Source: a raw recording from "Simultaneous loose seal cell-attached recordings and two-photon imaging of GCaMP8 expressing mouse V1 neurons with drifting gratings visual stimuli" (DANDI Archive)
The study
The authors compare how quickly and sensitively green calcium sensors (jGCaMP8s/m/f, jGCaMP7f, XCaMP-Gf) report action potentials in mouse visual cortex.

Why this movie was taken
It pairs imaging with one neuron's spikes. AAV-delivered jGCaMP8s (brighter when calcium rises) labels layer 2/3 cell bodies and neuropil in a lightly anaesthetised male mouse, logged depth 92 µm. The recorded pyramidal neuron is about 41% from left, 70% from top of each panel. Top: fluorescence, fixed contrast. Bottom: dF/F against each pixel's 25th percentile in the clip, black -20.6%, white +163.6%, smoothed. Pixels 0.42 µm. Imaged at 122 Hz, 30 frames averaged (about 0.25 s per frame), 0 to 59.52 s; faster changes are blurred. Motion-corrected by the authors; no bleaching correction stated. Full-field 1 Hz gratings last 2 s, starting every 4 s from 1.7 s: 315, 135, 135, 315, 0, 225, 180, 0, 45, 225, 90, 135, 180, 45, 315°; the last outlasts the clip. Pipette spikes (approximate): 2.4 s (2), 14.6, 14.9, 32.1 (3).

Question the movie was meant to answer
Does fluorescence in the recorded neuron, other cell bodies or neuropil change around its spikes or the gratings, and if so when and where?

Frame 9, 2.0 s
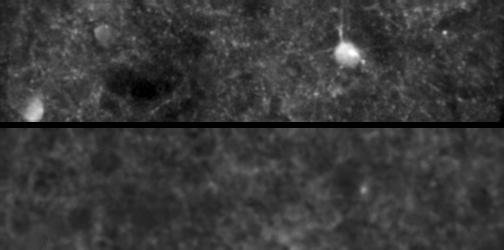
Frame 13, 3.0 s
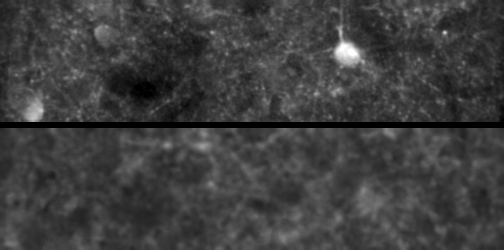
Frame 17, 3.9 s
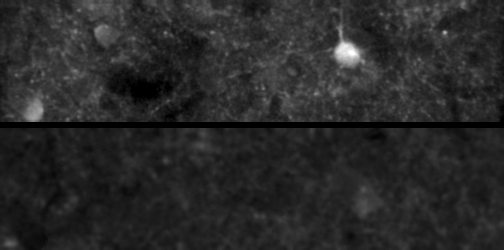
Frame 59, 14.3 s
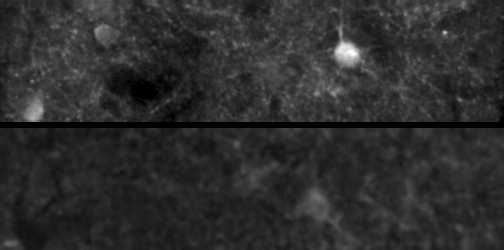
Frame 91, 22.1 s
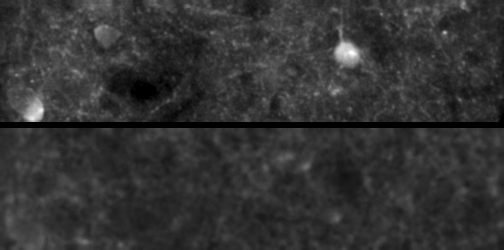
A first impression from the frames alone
A spatially separated set of neurites re-fires together about 1 s after some gratings end. Frames show the streak and curved process lit together at 1.5, 28.8 and 40.6 s. The streak is lit again at 52.6 s and faintly at 8.4 s. The segment beyond the brightest soma is lit at 1.5 and 40.6 s, with a spot near it at 28.8 s and a streak at the field edge at 8.4 s. The 28.8, 40.6 and 52.6 s events come 0.9 to 1.1 s after 180, 225 and 180 degree offsets; 8.4 s comes 0.7 s after a 135 degree offset. My notes treated the 1.2 to 1.5 s event as isolated spontaneous firing. Inference: this may be one branching axon or dendrite, or a small assembly, driven by a delayed offset or rebound event. The roughly 12 s spacing of the last three is three grating cycles and may be chance.

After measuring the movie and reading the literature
A brain neurite brightens after some moving stripes vanish
In one minute of mouse visual cortex, a short stretch of nerve fibre clearly brightened five times, four of them about half a second after moving stripes disappeared (4 of 14 disappearances) and one before the first stripes of the clip, but the nearby fibres said to belong with it often behaved differently.

Two decisive tests could not be run: repeating this over the whole 122 Hz recording, and a z-stack. Of those that could, several went against the claim.

The first reader saw three separated neurites fire together about a second after some gratings ended. The transients are real: process-shaped, present in both panels, with at most 0.05 px residual movement. The grouping fails. The far segment responds during 3 of 3 gratings at 135 degrees and shares only 2 of 6 onsets with the streak, which chance allows (p=0.12).

The streak brightens five times, at 0.5, 8.1, 28.3, 40.3 and 52.4 s, in the same place. Four onsets can be dated to an offset, 0.4-0.7 s earlier; the quoted 0.9-1.1 s is the displayed frames. The fifth precedes the clip's first grating. Thus 4 of 14 offsets were followed by an event and 10 were not. No supra-threshold onset falls within a grating, and injected 25% transients would have been detected there as often as in the early gap (88 v 91%); 15% transients would mostly be missed anywhere. Weaker bumps at 17.7, 20.7 and 25.6 s do not fit the pattern.

The timing is unlikely by chance for this site (four onsets p=0.001; below 0.001 for five against the field's events). It survives correction within this movie (0.015), but the four datable onsets do not survive correction over all 137 sites in six movies (0.14).

The curved process follows the two large events, is weak at 8.1 s, late in the first and absent at 52.4 s. It may be a branch or a different neurite.

Local events in general fall late in the gap, but are no commoner just after offset than late in the grating (45 v 48), so no general offset burst explains or supports the streak. Two of five other movies, including the same mouse, share the early-over-late pattern; three do not.

Averaging to 0.25 s could merge sequential events into apparent synchrony and blurs onset by up to a frame; the 60 s excerpt limits counts and hides the grating before frame 1; the percentile baseline and ring do not create the events. One focal plane cannot show continuity.

Nearest opened paper: PMC4537103, late orientation-selective rebound after grating flashes in awake V1. What remains new is a single neurite after 2-s gratings under anaesthesia. The source passages read do not describe it.

Verdict: an unreliable single-neurite offset response is the leading reading at about 0.45, with state-dependent spontaneous activity (0.32) and selected chance (0.20) still open. Cause, tuning and anatomy are inferred.

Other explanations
1) Spontaneous or state-dependent event permitted while grating-driven activity is falling, not an offset response of this neurite: about 0.32. For: 10 of 14 offsets empty; local events in this movie continue into the early gap and then drop (45 v 12), under light anaesthesia. Against: tighter than the field's own events (p<0.001); no supra-threshold onset during gratings.

2) Chance alignment plus selection: about 0.20. For: 4 datable events; corrected p 0.14 over all 137 sites. Against: first of 32 sites in this movie, 0.015 corrected within it.

3) Motion, focus or processing artefact: about 0.03. Against: at most 0.05 px shift; same five events in top and bottom panels and across rings. Local z movement not fully excluded.

4) Neurite of the recorded cell driven by its spikes: not supported, 0 of 5 events have a recorded spike. Its soma was dimmer than the field at 28.5 and 40.3 s, but 11% above field at 52.6 s (about 1 SD, as neuropil fell). A local event without somatic spikes is not excluded.

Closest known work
Nearest: PMC4537103 (opened, passages). Awake mouse V1; a brief grating flash evokes a late, orientation-selective rebound hundreds of ms later, also in L2/3 calcium imaging. Same: delayed, feature-selective post-stimulus activity. Differs: flashes, awake, somata; long-delayed LFP activity was not evident above some flash duration (passage truncated). Left as new: one neurite, after 2-s gratings, under anaesthesia.
PMC8655498 (opened, passages): V1 units respond when a drifting grating stops, strongest at preferred orientation. Differs: grating stays visible, awake, spikes.
PMC12369306 (opened, passages): post-inhibitory rebound spiking in isoflurane-anaesthetised mouse V1, larger with strong visual drive. Differs: optogenetic.
PMC6664352 (opened, passages): review warning that apparently branch-specific dendritic signals may be global events not invading all branches.
PMC5519560 (opened; no match for offset terms): neuropil grating responses in V1 L2/3.
PMC6974354 (abstract only): widespread correlated tuft transients, layer 5.
No paper was found showing a single neurite's offset response here; the search was limited to 10 queries.

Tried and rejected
One three-part assembly: rejected, segment dissociates. Offset locking of curved process alone p=0.14, of segment p=0.54. A 12 s rhythm: not supported, the 8.1 and 0.5 s events break it. Field-wide offset burst: not found, early gap 45 v late grating 48 events. Ring-choice artefact and phase-dependent detection loss: not supported for events of 25% or more. Motion, saturation, duplicate frames: excluded. Pixel-wise t-map over phase: uninformative, tracked loss of neuropil contrast. Not possible here: full-recording 122 Hz lags and all offsets, z-stack.

